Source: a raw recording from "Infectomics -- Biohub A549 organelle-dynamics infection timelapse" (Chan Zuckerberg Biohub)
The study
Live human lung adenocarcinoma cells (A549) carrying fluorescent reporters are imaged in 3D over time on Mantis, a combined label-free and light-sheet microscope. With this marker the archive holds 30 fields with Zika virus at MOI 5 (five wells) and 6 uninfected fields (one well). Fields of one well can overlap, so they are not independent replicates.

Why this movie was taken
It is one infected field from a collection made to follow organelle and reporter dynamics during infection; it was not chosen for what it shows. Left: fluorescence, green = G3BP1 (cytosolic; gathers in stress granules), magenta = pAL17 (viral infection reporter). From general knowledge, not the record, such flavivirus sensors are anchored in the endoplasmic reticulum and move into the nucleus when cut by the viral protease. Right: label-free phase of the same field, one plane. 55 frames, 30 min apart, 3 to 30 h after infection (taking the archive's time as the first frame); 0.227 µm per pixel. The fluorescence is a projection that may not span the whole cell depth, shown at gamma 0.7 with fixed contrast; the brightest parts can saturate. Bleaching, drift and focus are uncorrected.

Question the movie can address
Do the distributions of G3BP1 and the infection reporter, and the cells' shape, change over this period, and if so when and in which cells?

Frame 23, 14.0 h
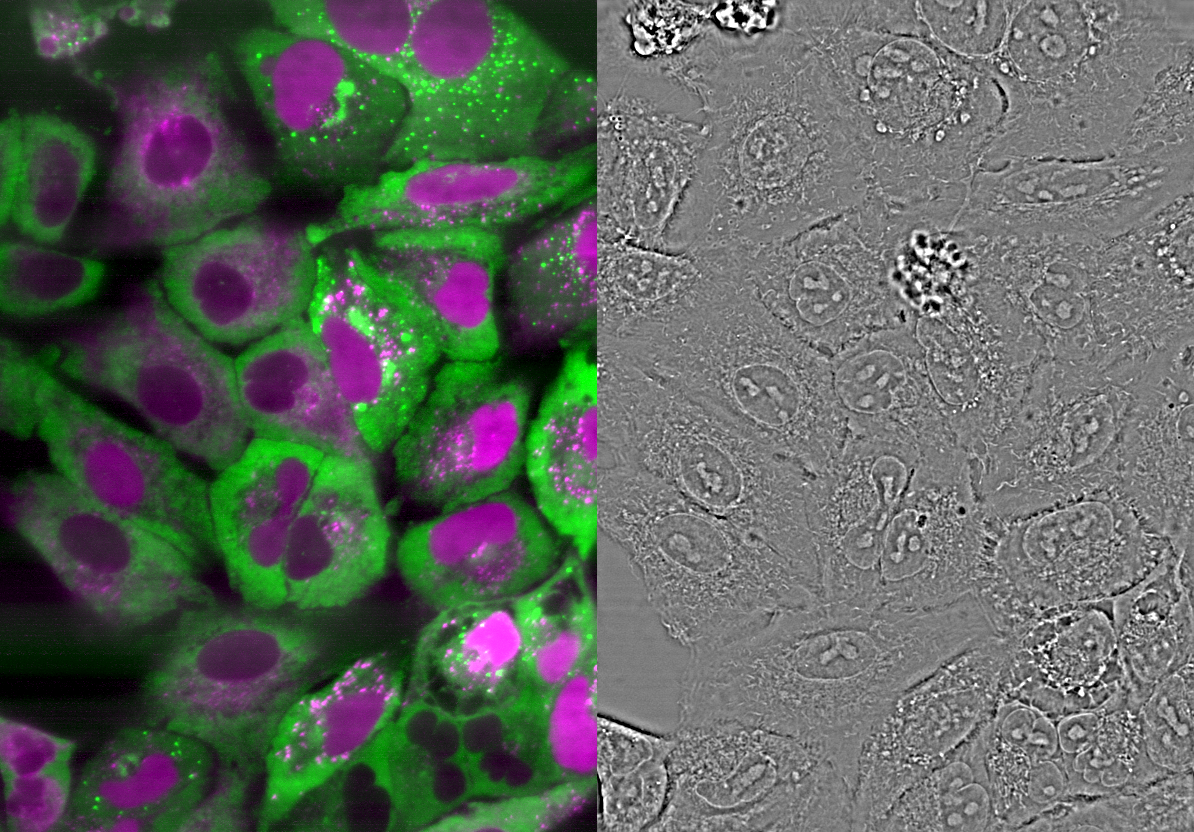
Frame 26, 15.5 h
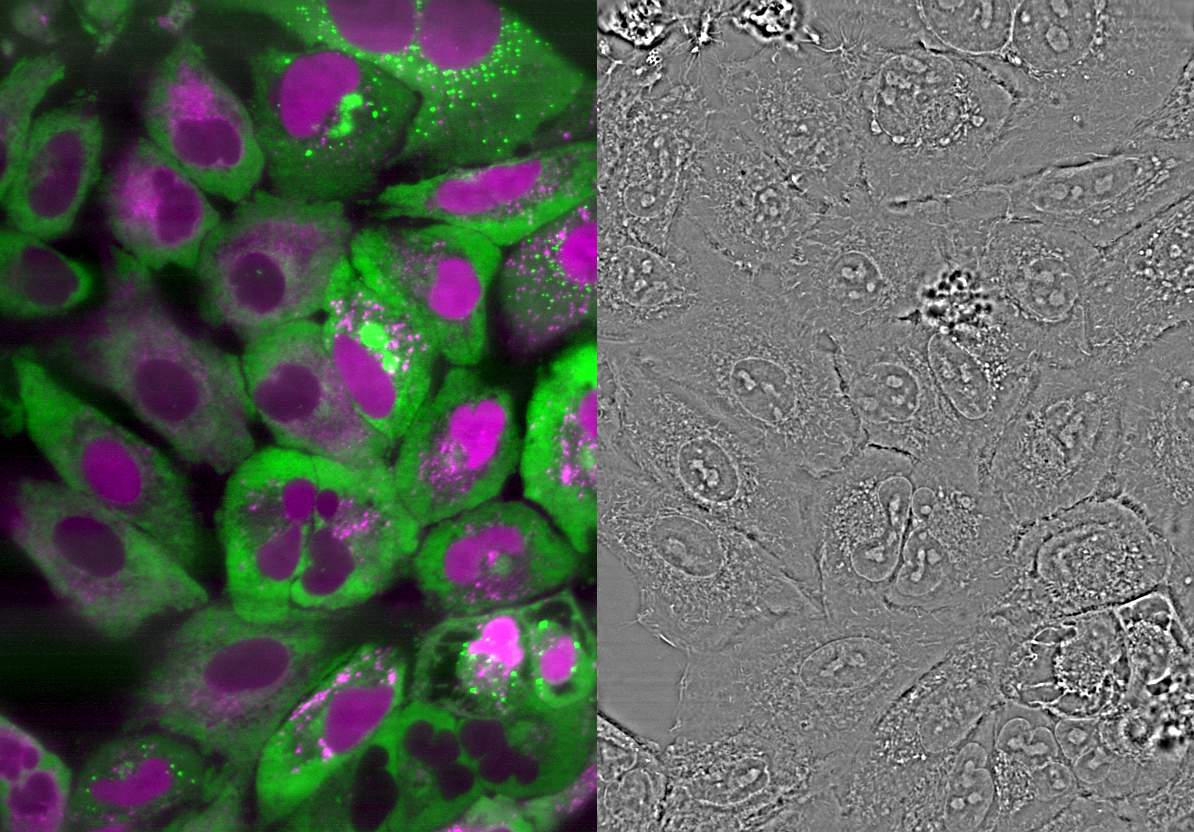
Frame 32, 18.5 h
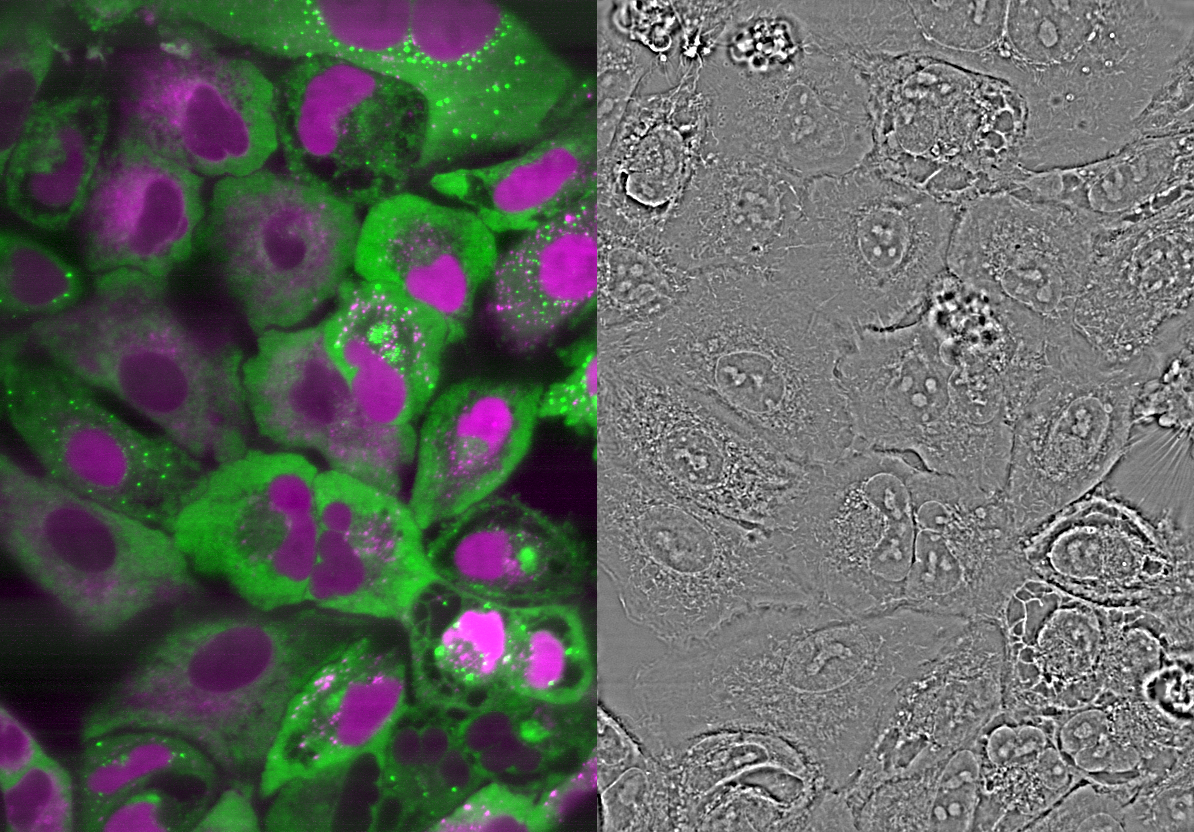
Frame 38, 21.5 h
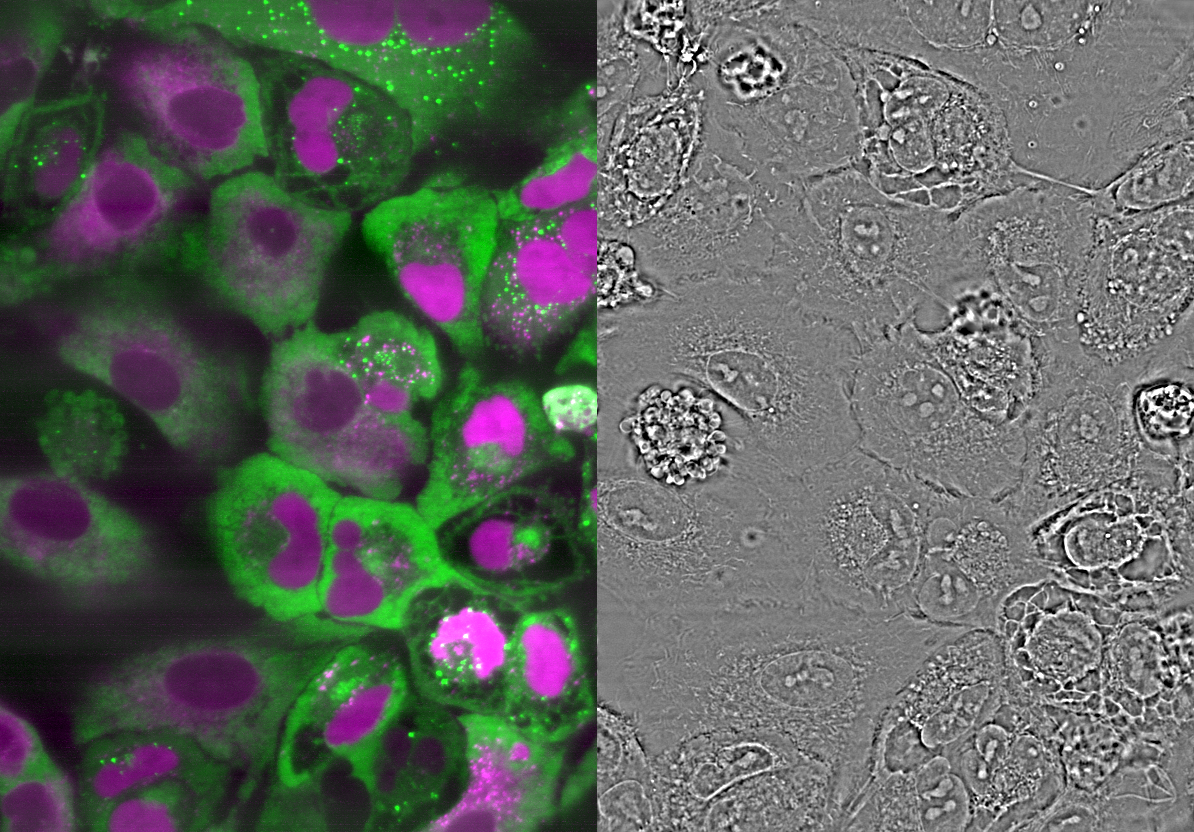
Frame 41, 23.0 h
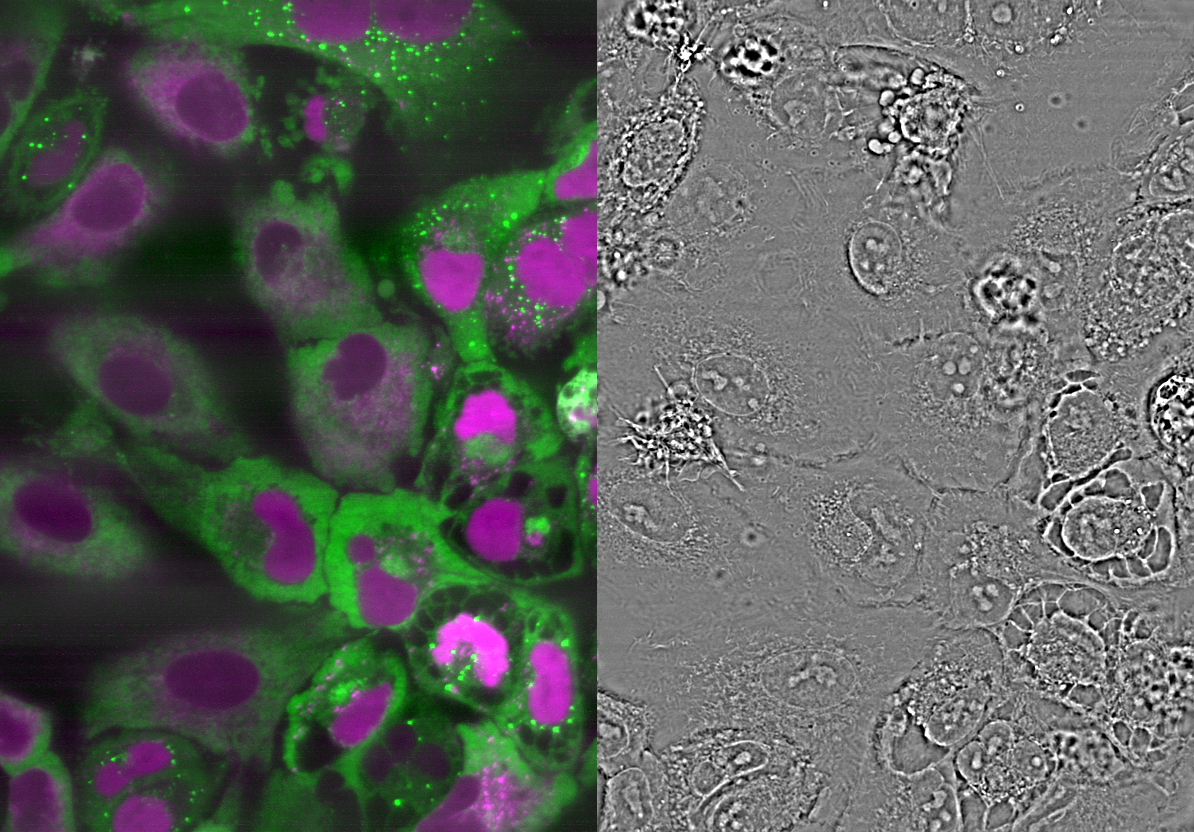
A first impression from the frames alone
One cell reverses vacuoles, peripheral clumps and its smooth G3BP1 body together within about 30 min. Seen: at 17.5 h the cell has dark spaces, peripheral G3BP1 clumps and a smooth rounded juxtanuclear body. At 18.0 h the spaces and clumps are gone, diffuse G3BP1 has returned and the body is grainy. It then stays spread for about three hours. Zika vacuolation is usually described as leading to death (established). Inference: a common physical control such as cell volume, ion or ATP balance could drive both swelling and condensate state, so both reset together.

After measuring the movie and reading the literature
Infected cell's vacuoles vanish while protein body breaks up
In one Zika-infected cell, dark spaces that had opened within the previous hour or so were gone in the next half-hour frame, as a large body of the stress protein G3BP1 broke into grains; in other cells these changes happen separately, and this cell still collapsed about four hours later.

What cannot be tested comes first. The full 3D stack, faster imaging and markers for volume, ER lumen, membrane and viral RNA are not available, so no cause is tested. The projection may miss cell depth and phase is one plane: a local depth change or a gap between cells could have produced part of the apparent closure. Clipped display hid the body's texture before it broke up.

What is seen: a Zika-infected cell in well C5 has an even cytoplasm and a bright juxtanuclear G3BP1 body at 16.5 h. Dark spaces of about 41 µm² open by 17.0 h, puncta surge to 26 at 17.5 h, and by 18.0 h no internal dark space is measured, diffuse G3BP1 has risen, puncta have fallen to 10, and the body is grains, its saturated fraction falling from 0.91 to 0.06. Sharpness elsewhere does not change at that step.

This is not a joint reset. Onsets are staggered, 8-10 puncta remain to 20.0 h, and the body stays granular. Outlined area falls from 613 to 461 µm² between 18.0 and 20.0 h, and the cell collapses at about 22 h. Summed green fell too, so transfer of G3BP1 into the diffuse pool is not shown.

The combined event is 1 of 8 followed cells with dark spaces, and 0 of 4 other infected movies. Clear closure is 2 of 8, both in this movie; the automatic measure does not validate the second. Body loss within 0.5-1 h of opening is 3 of 7, but two of those bodies were already dimming before their spaces opened. Two cells keep a body or perinuclear zone beside large spaces, a B5 body dims before clear spaces, a D5 cell turns granular well after spaces are present, and two break-ups show no internal spaces. One C6 body dissolves and re-forms. Cells were chosen by eye. The single uninfected movie, sampled every third frame, shows none of this, which is weak for such brief events.

Inference: opening of spaces and G3BP1 remodelling vary separately and overlapped here (about 0.65); the first reader's common physical control is not supported.

The nearest paper opened, PMC10830107, reports stress granules in 10% of Zika-infected A549 cells and no G3BP1 enrichment in replication organelles, so the body should not be called one. Vacuolation leading to death is known (review), as is granule turnover with other viruses. What is left is the timing in single cells and closure of spaces in two. The search covered open papers only; the record reports none of it.

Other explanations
Common physical reset (volume, ions, ATP), about 0.1. For: closure, diffuse G3BP1 rise and puncta fall in one interval; area 588, 665, 701, 613 µm². Against: staggered onset, no return of the body, parts separate in other cells. Area is not volume; the decisive tests cannot be run here.
Opening of spaces, or its cause, breaks up the body 0.5-1 h later, about 0.12. For: focal, main upper and C6 lower-left cells (3 of 7). Against: 2 keep the body or zone (B6, C6); a D5 cell has spaces by frames 24-26 and clear granules only from about frame 29 or later; a B5 body dims at about frames 40-42, before clear spaces at 43-45; two break-ups have no internal spaces.
Local depth change, tilting or gaps outside the cell as the whole explanation, about 0.13. For: projection may not span the cell, phase is one plane, debris lies over the cell, neighbours move, a dark gap remains outside. Against: no field-wide change, and the body stays in place (373,338 to 379,334) while texture changes. Not excluded.
Saturation alone: does not explain the break-up (fixed contrast; saturated fraction 0.91 to 0.06), but hides texture before it.

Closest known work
Nearest opened: PMC10830107 (passages read). Same: ZIKV, A549, G3BP1. Fixed cells at 24 h; 10% of ZIKV-infected cells had stress granules; G3BP1 not enriched in replication organelles; induced condensation disrupts them. Differs: no time course; passages read do not describe break-up of a juxtanuclear G3BP1 body or vacuoles. It also says wild-type A549 make RNase L bodies rather than stress granules in response to dsRNA, so puncta identity is open.
PMC6971992 (review, passages read): time-lapse and EM of ER-derived vacuoles leading to paraptosis-like death in ZIKV infection, citing Monel 2017 (not found or opened). Passages read do not describe closure.
PMC6613768 (passages read): ZIKV relocalises stress-granule proteins; fixed cells and knockdown.
PMC13497286 (passages read): live G3BP1 granules form and dissolve in MHV and SFV infection.
Not opened, abstracts only: PMC7921423, PMC7948973 (osmotic change and reversible condensates); PMC11274238 (reversible vacuolation in uninfected fish cells).
Left as new: single-cell timing, and closure of spaces in two ZIKV-infected cells before death of one of them.

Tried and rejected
Automatic counting of large bright bodies failed to separate infected from uninfected (main 27-48, uninfected 22-44 per frame) because cell edges are counted; so absence in the control has no number behind it. The puncta count in a check includes unspecific spots (uninfected 36-220, main 157-461) and was not used.
Enclosed dark area for the right-hand main cell is 14, 28, 40, 77, 62, 12, 13, 13, 17, 34, 39 µm² at 18.0-23.0 h: it includes gaps between cells, falls at 20.5 h while the pictures still show spaces, and rises later. It does not validate the closure, which rests on pictures.
Thresholded body area and CV in a check failed after break-up; the disk of a check replaced them. In a check the upper-cell tracker jumped to a neighbour at frames 34-36; its disk also fell 0.79 to 0.53 over frames 27-31, before and during space onset, so fading began before the spaces. In a check the C6 peak moves at frames 30, 31, 39-41 and may follow other spots; it also fell gradually 0.89 to 0.64 over frames 34-37, before the final loss.
Both gradual declines speak against a sharp trigger by the spaces.

